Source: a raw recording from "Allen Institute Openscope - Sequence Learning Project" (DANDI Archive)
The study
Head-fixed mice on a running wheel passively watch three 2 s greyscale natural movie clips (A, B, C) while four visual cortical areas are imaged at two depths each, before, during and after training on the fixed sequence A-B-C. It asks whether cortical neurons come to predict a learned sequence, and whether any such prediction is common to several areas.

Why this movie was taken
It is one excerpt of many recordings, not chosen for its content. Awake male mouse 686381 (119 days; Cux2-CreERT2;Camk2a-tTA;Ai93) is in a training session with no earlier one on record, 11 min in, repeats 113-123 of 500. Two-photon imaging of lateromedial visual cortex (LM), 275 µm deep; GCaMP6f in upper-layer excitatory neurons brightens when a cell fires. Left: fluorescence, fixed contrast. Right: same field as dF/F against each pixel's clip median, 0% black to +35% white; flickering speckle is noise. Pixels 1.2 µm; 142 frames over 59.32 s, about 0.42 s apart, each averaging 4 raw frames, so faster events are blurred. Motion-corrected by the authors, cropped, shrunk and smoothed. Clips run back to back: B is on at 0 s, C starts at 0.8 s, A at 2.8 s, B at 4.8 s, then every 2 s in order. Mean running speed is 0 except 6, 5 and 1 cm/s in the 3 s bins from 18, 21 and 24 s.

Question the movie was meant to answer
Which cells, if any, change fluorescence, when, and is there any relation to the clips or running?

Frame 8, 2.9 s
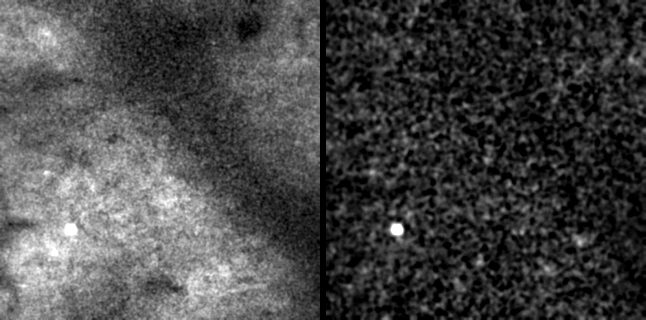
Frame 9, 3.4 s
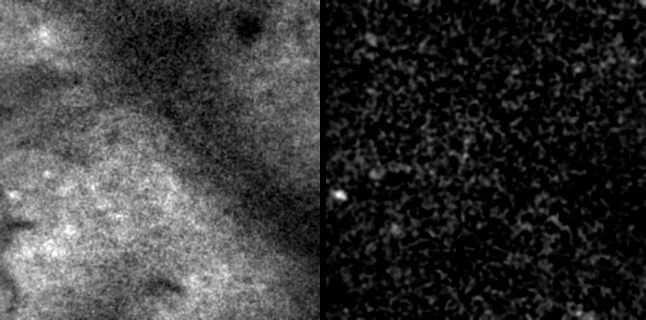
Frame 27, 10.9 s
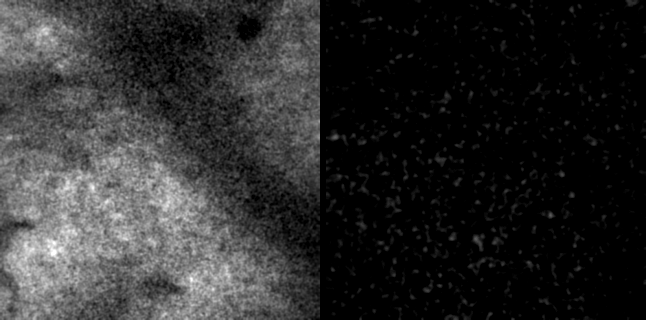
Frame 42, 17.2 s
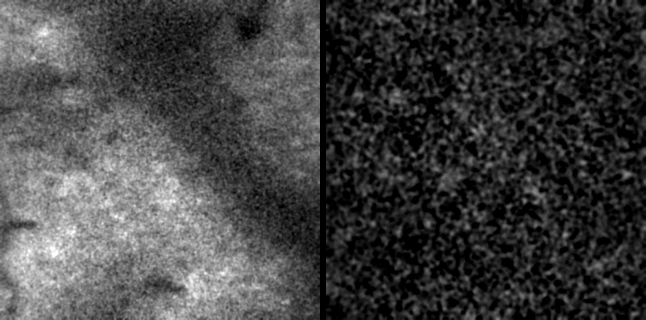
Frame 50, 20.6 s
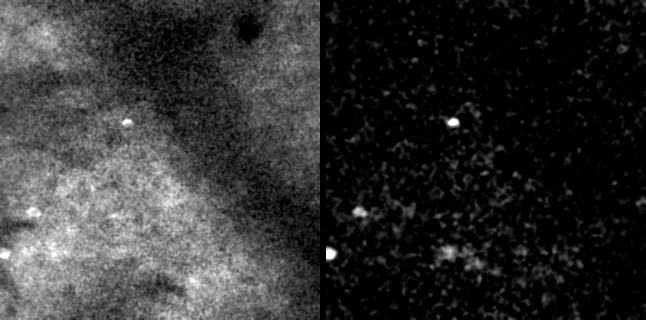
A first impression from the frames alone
One LM neuron marks the end of clip C with near one-sample timing, at rest and during the run. Seen: the same soma brightens at about eight of ten C-to-A switches (2.9, 14.7-15.1, 21.0, 26.9, 32.8, 38.7-39.1, 45.0, 50.9 s), always within about a sample of the boundary, and only one of these falls clearly in the run. Established: upper-layer visual neurons respond sparsely and selectively to natural movies, and GCaMP lags spikes, so a rise this close to the switch mostly reports input from late C. Inference: it responds to C's last images or to C ending. In a fixed order this looks like prediction of A. The other excerpts cited in the summary (random order, C followed by A, B or grey) argue that it does not need A next. What is unresolved is late image content versus clip offset, and whether training changed its reliability.

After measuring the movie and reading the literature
One visual neuron fires as clip C ends
One spot that looks like the same brain cell in a mouse's visual cortex lit up at 26 of 28 endings of one film clip, on three days over two weeks and whatever came next, so it follows that clip's images or their ending rather than predicting the next clip.

The test that would name the cause, changing how clip C ends, cannot be run here, and true time stamps are missing. What can be said is when one cell fires.

In lateromedial visual cortex a single soma brightens at 8 of 10 C-to-A switches, by 10-22% (3.7-8 noise units), and at 0 of 20 other switches. Seven of the eight events occur at rest. The first reader's times are right, though the count falls to 5 of 10 with a smaller region at the same threshold, and responses usually last two or three samples.

Because the cell was picked from this movie, the other days are the fair test. Re-aligning on vessels places a bright soma within two or three pixels of the predicted spot in both other recordings of the mouse; chance of such a match is under 1% in each. Four days later it responds at 10 of 10 C ends. Nine days after that, in random order, it responds at 8 of 8: four before C, two before B, one before A, one before grey. It is silent at grey-to-A (0 of 5) and grey-to-C (0 of 3). The independent total is 18 of 18 C ends against 1 of 42 other switches; with the main movie, 26 of 28 against 1 of 62.

So the cell needs neither A next nor B before. Prediction of A, a general switch signal, A's first images, running and artefact are all unlikely. Averaging and smoothing blur the timing but cannot confine a response to one soma and one clip's end.

Late images or ending? Samples stamped within 0.1 s before the switch are already at 0.68-1.0 of the event peak. Depending on the stamp convention, calcium starts 0.02-0.12 s after the switch, which fits either cause, or 0.09-0.19 s before it, which requires late images. I put late images at about 60%.

Several results count against a broader story. Other late-C spots are inconsistent across days, such as 6/10, 2/10 and 2/8. Only 1 of 23 active spots, this one, has a same-position partner in either other movie, which may reflect differing depth, sparse activity or instability. One mid-C sample in random order is raised, possibly by a neighbour. No training effect is shown (p=0.47).

Brief movie-locked responses are well known. The nearest paper opened reports V1 episodes precise in time across weeks but unstable in gain (PMC8397750); another finds the strongest events most stable (PMC8397766). No paper from this dataset was found. What is left as new is one LM example that, if it is the same cell, keeps its moment in a clip over 13 days, inside and outside the trained order.

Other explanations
1. C-specific offset or cut response, about 35%. FOR: the response straddles the cut and occurs before all four kinds of successor. AGAINST: no response at A or B endings. Untested: no manipulated ending of C.
2. Learned prediction of A, under 3%. AGAINST: fires at C-to-C, C-to-B and C-to-grey (7/7) and is silent when A follows grey (0/5). It was also present at repeats 113-123 of the first recorded training session. Caveat: the only random-order movie of this field is after training, and only one C-to-A occurs in it.
3. First images of A, under 2%. AGAINST: 0/5 at grey-to-A; fires when A does not follow.
4. General switch or luminance-change cell, under 2%. AGAINST: 1/62 non-C switches.
5. Imaging or processing artefact, under 2%. AGAINST: one soma against its own ring, and it follows the stimulus when order is randomised.
6. Running or arousal, under 2%. AGAINST: 7 of 8 main-movie events at rest.
7. Different neurons at the same place on different days, about 10%. This would leave the main-movie result and the random-order result standing separately.

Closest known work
Nearest: PMC8397750 (opened, passages). V1 L2/3 neurons give brief episodes at fixed times in a repeated movie, precise across weeks but unstable in gain (median 0.66 s). Same: a brief, clip-time-locked response that recurs across days. Differs: V1; no randomised clip order in the passages read.
PMC8397766 (opened, passages): V1 movie responses drift, but the strongest events are the most stable and least redundant; it names higher visual areas as an open test. Same: one strong recurring event among less stable neighbours. Differs: LM, one cell, 13 days.
PMC10619982 (opened, passages): movie-fields in nearly all LGN, V1 and AM-PM neurons, present at rest and surviving scrambled order in visual areas. Same: content-driven fields. Differs: electrophysiology-based units, 30 s movie.
PMC10849505 (opened, passages): V1 sequence learning, raised activity at an omitted element's time, no clear substitution errors. Differs: images in V1; this cell shows no need for order.
Left as new: one LM example, in a trained sequence and out of it.

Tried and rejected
Reliability rising with training: 8/10 then 10/10, Fisher p=0.47; nominal depth and display contrast also differ. Not shown.
Amplitude across days: peaks are clipped white, so not compared.
Late content versus offset by sub-frame fit: the answer flips with the unknown timestamp convention.
Clock calibration from other cells: too few clean onsets. From field and vessel-shadow brightness: both vary together, so neuropil and light leak are not separable.
Stable tiling set of late-C cells: rejected, the four tested are inconsistent across days.
Uniqueness: it is the most strongly locked of 23 spots in the main movie and 22 on the second day, but 6 and 14 spots are phase-locked at p<0.01 (uncorrected), so it is not alone.
Could processing have produced it? The 4-frame averaging and smoothing blur timing and can make samples look raised before the cut, so sub-frame lead is not claimed. They cannot confine it to one soma or to C ends. The 59 s excerpts limit it to 28 C ends out of the many shown; excerpts were not chosen for content. Selection of the cell inflates only the main-movie figure.

